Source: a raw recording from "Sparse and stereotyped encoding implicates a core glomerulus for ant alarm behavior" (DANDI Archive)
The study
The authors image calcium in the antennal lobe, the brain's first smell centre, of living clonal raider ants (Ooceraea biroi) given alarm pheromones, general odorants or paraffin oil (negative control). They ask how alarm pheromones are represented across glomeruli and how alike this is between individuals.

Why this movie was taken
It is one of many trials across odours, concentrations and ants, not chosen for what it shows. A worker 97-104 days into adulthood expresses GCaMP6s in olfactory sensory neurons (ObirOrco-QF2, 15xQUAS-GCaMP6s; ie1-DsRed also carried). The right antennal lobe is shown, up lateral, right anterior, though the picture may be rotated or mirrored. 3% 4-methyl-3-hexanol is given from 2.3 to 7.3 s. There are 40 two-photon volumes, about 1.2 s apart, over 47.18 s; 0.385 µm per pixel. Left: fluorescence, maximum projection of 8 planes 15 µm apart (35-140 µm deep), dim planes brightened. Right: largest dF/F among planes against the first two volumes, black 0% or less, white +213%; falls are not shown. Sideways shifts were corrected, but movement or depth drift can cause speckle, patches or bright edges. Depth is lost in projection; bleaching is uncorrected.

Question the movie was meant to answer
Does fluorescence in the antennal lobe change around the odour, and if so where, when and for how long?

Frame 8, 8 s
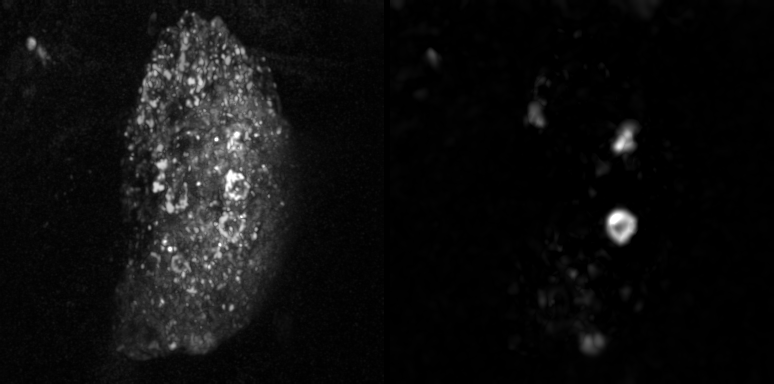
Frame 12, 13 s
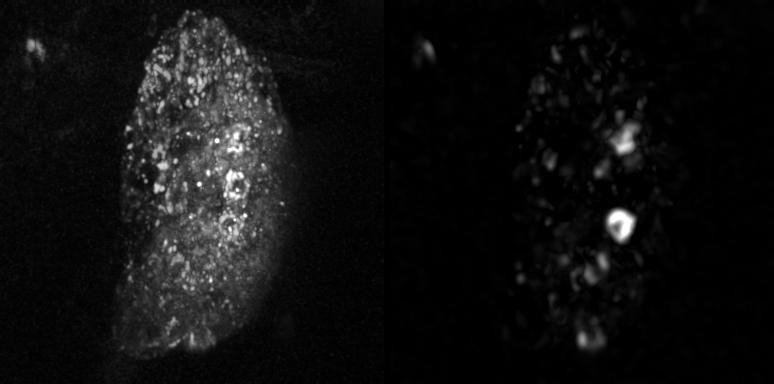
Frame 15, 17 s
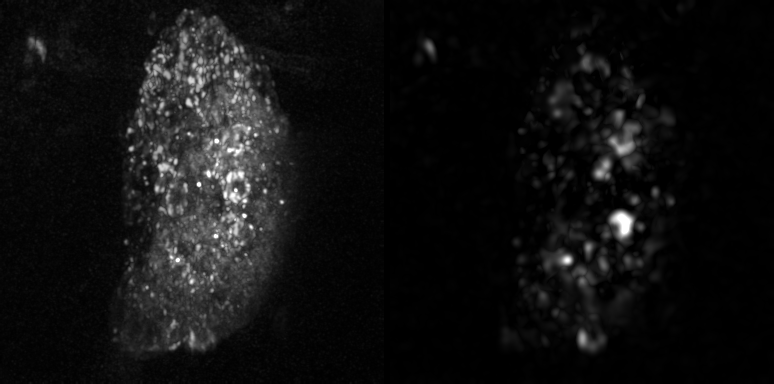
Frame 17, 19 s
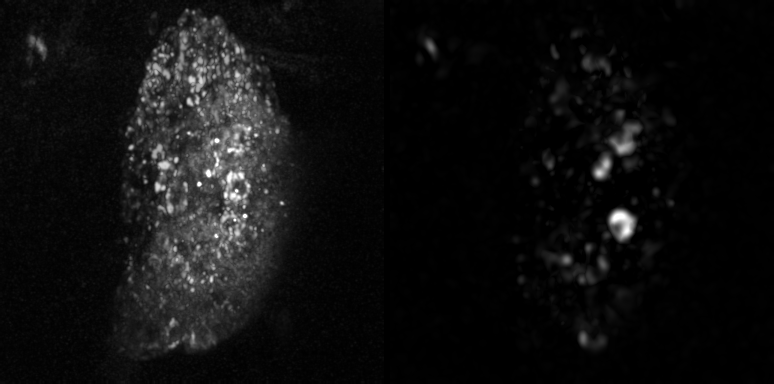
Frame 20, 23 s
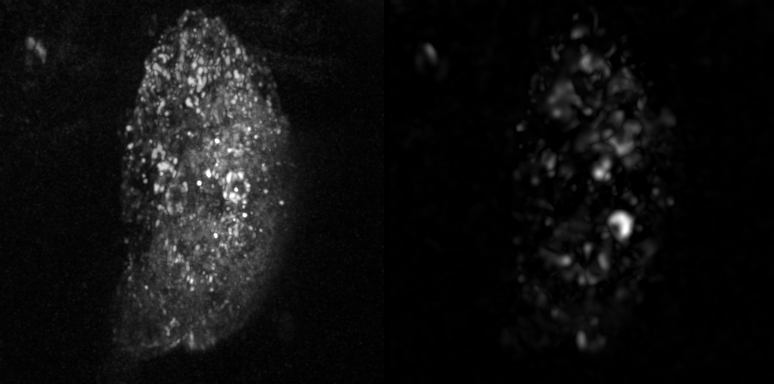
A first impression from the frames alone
A third axon group rises late and recovers last, out of step with the main pair. Seen: a faint patch at 8-10 s strengthens until about 17-24 s while the main pair are already dimming. It contracts from a two-lobed oval to one compact spot and is still visible in the quiet volume at 47 s. Known: Orco-driven GCaMP6s reports sensory axons, and indicator decay is much shorter than this. Inference: these axons may have a slowly activating or slowly released receptor, receive prolonged odour, or clear calcium slowly. A slow group might extend an alarm signal beyond the pulse. Depth drift is a serious rival because a displaced grain lies beside the patch and no certain counterpart was found in the repeat trial.

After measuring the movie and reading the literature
Late-glowing smell axons seen in one trial only
In one of two recordings of the same ant smelling the same alarm pheromone, a tiny spot and thread, probably smell-nerve fibre, brightened 7-10 seconds later than the main responding spots, and the spot was still bright after the others had gone dark; what caused this is untested.

First, what is missing. Only a projection of eight widely spaced planes is available, with no structural channel and no paraffin-oil trial. The one same-odour repeat in this ant came out against the first reader's explanation.

The patch itself is there, in 1 of 2 hexanol trials of this ant. It has two parts: a compact spot, and a second lobe with a thin thread. Both are weak at 8-12 s, when the two main glomeruli peak, and are strongest near 18-21 s, when those are fading. In raw fluorescence the spot rises 112% and the lobe 47%, against a maximum of 60% among 1,500 control discs. "Recovers last" fits only the spot. The lobe and thread return to baseline about as fast as the main pair.

Drift was the main worry, and it is partly borne out. The tissue pattern changes just as the patch rises, and the spot flickers in jittery frames before that. Drift components explain more of the patch than of the true glomeruli. Grains give equally bright spots in a sister movie. I therefore compared frames whose surrounding texture was similar. The spot reads about 90 before, 190 at its height and 150 at the end; the lobe reads about 105, 160 and 107. Comparable repeat frames read 82-111 and 102-118. A rigidly moving grain should not do this, so calcium is the better reading, at about 70%. Local movement is not excluded, and the spot's late residue may be partly depth.

The cause is untested. A stable slow group of neurons should return with the same odour, but the repeat gave 2% and 12% late. A weak patch 3-6 micrometres away in the repeat could not be told from control tissue. The ketone pheromone gave nothing here. The event could be a variable odour response, or a spontaneous or injury-related rise in one or a few axons; nothing separates these. Lingering odour or slow indicator alone is unlikely, because neighbours in the same volumes peaked 7-10 s earlier.

Late peaks do occur elsewhere in this ant. The flank of the second glomerulus peaked near 17-18 s in 2 of 2 alcohol trials and not with the ketone, while another nearby patch peaked late with the ketone. These were found after the fact and not depth-matched, so they are leads only.

The source paper could not be opened. The group's follow-up scores frames 9-14, which would largely miss this event. Delayed and offset sensory responses are known in locusts, and distinct post-odour patterns in fly sensory axons. What remains is one unrepeated event of a known general kind.

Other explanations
(1) Depth drift or local non-rigid movement exposing a structural grain, about 20% as the whole cause. For: points a-g in the details. Against: P1 and P2 differ by 40-100 grey levels between frames of similar texture, P2 and the thread vanish again, and the repeat shows no such spot in comparable frames.
(2) A stable slow receptor class or glomerulus, the first reader's inference, about 10%. For: a weak late patch 3-6 um away in the repeat; late peaks exist elsewhere in this ant: (247,128) with hexanol and (247,162) with heptanone, the latter at 21.8 s. Against: 0 of 1 same-odour repeats at this place and strength.
(3) Lingering odour or slow indicator alone, under 5%. For: all responses decay slowly (no-offset tau 9-16 s, P1 30 s). Against: neighbours in the same volumes peaked 7-10 s earlier.
(4) Display, projection or averaging: the fixed contrast and dF/F map cannot create the rise seen in the left panel. The 8-plane maximum projection, 15 um apart, could mix depths or show a grain moving into a plane (rival 1); it also hides which plane the patch is in. Bleaching only lowers signal (lobe mean down about 10%).

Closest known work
Nearest: PMC9925048 (passages opened). Locust receptor neurons show reliable excitatory, delayed, offset and inhibitory spike motifs. Same: some sensory neurons respond late. Differs: reproducible spiking to 1-4 s pulses; here one slow calcium event that did not repeat. Left as new: only a single late event in adult ant axons.
PMC11265976 (passages opened): same ant line and method; 3-hexanone response in PGb declines more slowly in old ants. Whole glomerulus, another odour, age effect.
PMC5960692 (passages opened): Drosophila sensory axons have post-odour patterns unlike the during-odour ones; glomerular and reproducible for an odour.
PMC6581506 (passages opened): Drosophila sensory-terminal calcium is sustained and kinetics differ by glomerulus; long flickering stimuli.
PMC8270923 (passages opened): Xenopus tadpole; presynaptic calcium within a glomerulus is homogeneous and unstimulated traces show few distinct events, which speaks against spontaneous events being common there.
PMC13733831 (abstract only): spontaneous sensory-neuron calcium transients in developing ants of this species; not adults.
PMC10334690: not accessible.

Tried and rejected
Pure lateral shift: 0.5 px or less throughout. Drift components as regressors: they absorb odour signal too, and the late template also fits RG and SG (coefficients 0.87 and 0.85 against 0.71 at P1), so that fit is not specific and gives no verdict. A look-alike in the repeat at (218,175) jumps between about 85 and 175 from volume to volume, so it is a grain. The heptanone hot spot at (236,193) lies on a dot inside the ring, falls sharply at f25 and was judged a probable grain, but was not proved so. The repeat patch at (210,158) was not separable from controls. The late-event scan in other ants was dominated by motion in one. First analysis script failed on an import.

